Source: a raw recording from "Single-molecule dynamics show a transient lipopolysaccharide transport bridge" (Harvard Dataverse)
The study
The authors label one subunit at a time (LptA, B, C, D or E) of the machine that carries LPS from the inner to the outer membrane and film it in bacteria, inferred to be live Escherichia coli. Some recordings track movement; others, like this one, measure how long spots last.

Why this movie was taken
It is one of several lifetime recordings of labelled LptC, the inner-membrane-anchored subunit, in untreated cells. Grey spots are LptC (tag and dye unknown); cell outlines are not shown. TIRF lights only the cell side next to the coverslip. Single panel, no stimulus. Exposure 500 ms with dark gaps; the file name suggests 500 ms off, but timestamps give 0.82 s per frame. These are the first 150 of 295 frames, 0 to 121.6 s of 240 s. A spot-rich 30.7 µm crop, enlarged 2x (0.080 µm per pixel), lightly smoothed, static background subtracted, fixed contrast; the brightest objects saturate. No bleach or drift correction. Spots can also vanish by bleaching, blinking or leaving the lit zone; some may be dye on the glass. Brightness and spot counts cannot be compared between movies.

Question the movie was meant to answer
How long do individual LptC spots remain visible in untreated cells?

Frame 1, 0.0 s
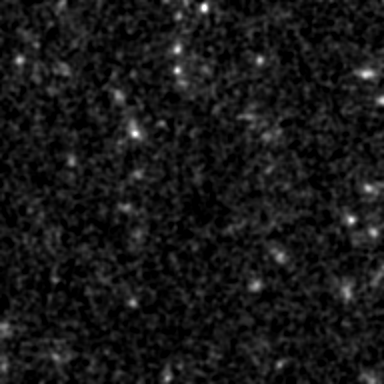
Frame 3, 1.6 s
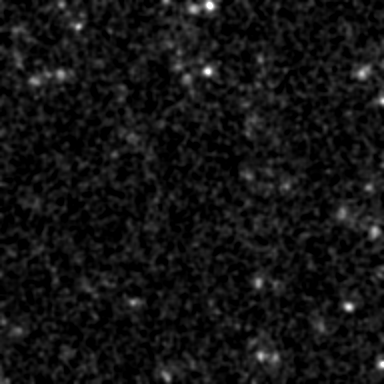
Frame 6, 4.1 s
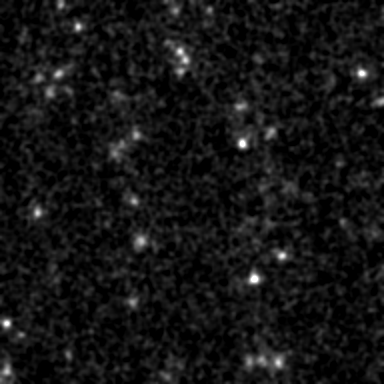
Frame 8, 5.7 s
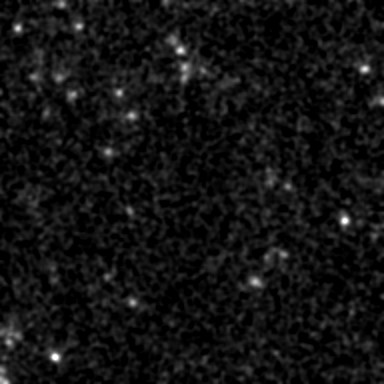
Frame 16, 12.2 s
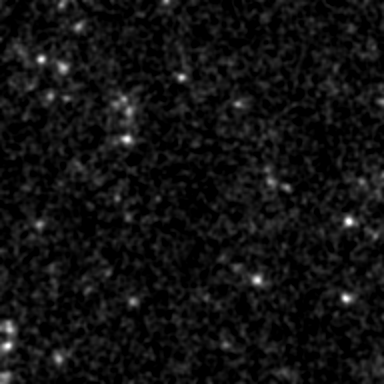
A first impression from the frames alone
Weak, unmoving signal lit through most of the movie inside a busy LptC region. In the close-ups a faint compact signal sits at the same place at 0.0, 12.2-17.1, 27.7, 37.5, 43.3-48.2, 55.5-58.8, 65.3-72.6, 89.8 and 97.1-117.5 s, while bright LptC comes and goes around it. The notes mention a dim persistent signal only around 40.8 s. The summary argues that the longest persistence marks off-cell dye, but this source lies among mobile LptC and probably falls below the brightness cut-off. It could be a very long-lived bridge on a part of the cell farther from the glass, where weaker light also slows bleaching. It could equally be a dye particle under the cell, autofluorescence, incomplete static subtraction, or repeated visits to one site.

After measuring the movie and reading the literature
Dim, unfading dot near LptC, probably stuck material
One faint dot stays lit and still for all 150 frames without measurable fading, close to but not within the main band of moving LptC; material stuck to the glass is the likeliest cause, but the film has no cell outlines to prove it.

LptC is anchored in the inner membrane and joins the bridge that carries LPS outward. A spot still for minutes could be an unusually durable bridge. The decisive tests (cell outline here, unlabelled cells, the full raw trace) cannot be run, so what follows separates what is seen from what is inferred.

Seen: one dot is above its surroundings in 150 of 150 frames, with no filtered gap longer than one frame. The first reader's gaps were noise. Net brightness is flat, with a slope of +1.4 ± 3.6 per 120 s on about 41; raw brightness drops only as the background does. Its position is fixed within error.

Could the processing have made it? Averaging helped to locate it, but the trace is from single frames. The movie was cropped, enlarged, smoothed, clipped and background-subtracted. Clipping biases late background, yet two background estimates agree. A smooth background should not leave a point-sized dot that drifts with another dot. Only the first 150 of 295 frames were available, so later bleaching is unseen.

Its setting is ambiguous. It is beside the main LptC stripe and below a smaller patch, with 10 transient detections in the ring around it, against 1 at a typical random place and 21 at a typical LptC visit.

Similar dots often have no LptC nearby: 17 of 28 criterion-passing dots in the five LptC movies, and 6 of the 11 other flat ones. One in this movie is almost equally bright. In the outlined movie 0 of 6 steady dots fall in cells, against 91% of transient detections, and injected spots of comparable amplitude in cells were recovered in 86-98% of trials.

Against this, 3 of those 6 lie within 6 px of a cell, and only 2 of the 6 are flat. Two flat dots in another LptC movie have abundant LptC around them, as do most steady dots in the LptB movie. Recovery in cells falls to 53% for dimmer spots.

I judge stuck fluorescent material most likely (about 70%), then persistent cell material (18%) and a bridge (7%). The cause is untested for this dot, and I do not extend it to all steady dots. Immobile stuck probe is a published hazard (PMC3774629), so nothing new in principle remains. The source paper could not be read. Practical inference: such a dot could lengthen measured lifetimes if not excluded.

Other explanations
1. Persistent non-bridge cell material (LptC aggregate, autofluorescent granule), about 18%. For: LptC in the ring and possibly cell-associated flat dots in another LptC movie. Against: no net decay, and injected in-cell spots would have been seen in the outlined movie, where none was. Fading haze is a weak argument against, because off-cell background falls by a similar fraction (13.6 to 5.2; near the dot 23.8 to 8.6).
2. A very long-lived LptC bridge on a weakly lit part of a cell, about 7%. For: dim, steady, near LptC. Against: one dye would need to survive 150 exposures of 0.5 s (about 75 s of light); no step seen. This dye's bleaching lifetime was not measured, so survival is not excluded.
3. Repeated visits to one site, under 1%: no miss longer than one frame.
4. Incomplete background subtraction or camera pixel, about 2%: the subtracted background is described as smooth; the dot is point-source sized and drifts with another dot.
5. Bleed from the bright hold: unlikely to matter; net is 39.1 with and 42.1 without a bright neighbour.

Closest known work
PMC3774629 (passages opened) is the nearest. Same: probe stuck to the substrate gives immobile spots that contaminate live-cell single-molecule data, and they cannot simply be filtered out because real targets may be immobile. Differs: EGFR affibodies on mammalian cells. Left as new: nothing in principle; only one example in this LptC recording.
PMC5974193 (abstract only): impurity emitters in toluene used for spin-coating on cover glass; they blink fast, unlike this dot.
PMC6536506 (opened with a word search, no match) and PMC11458178 (passages opened): nothing on this point.
PMC10842706 (source): not readable.

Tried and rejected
Withdrawn after checking: that the outlined movie settles the matter (only 3 of 6 dots are well clear of cells, and only 1 of those is flat); that fading haze rules out cell material (off-cell background fades too). The drift-inflated bootstrap was replaced. Steady counts vary with the cut-off: 7 then 6 in the outlined movie and 14 then 12 in the LptB movie. The ring test can also count outlying detections of another dot or of debris, as is likely for (181,366), which has a neighbour about 11 px away, and for the bright LptB objects. Dropped: a density-map cell mask that the dots themselves inflate; link-based lifetimes, which split this dot because it hovers at threshold; a brightness percentile dominated by noise. A first phase mask (18% of area) was replaced by one of 27%. Not possible: unsubtracted 295-frame trace, unlabelled cells, depth change.

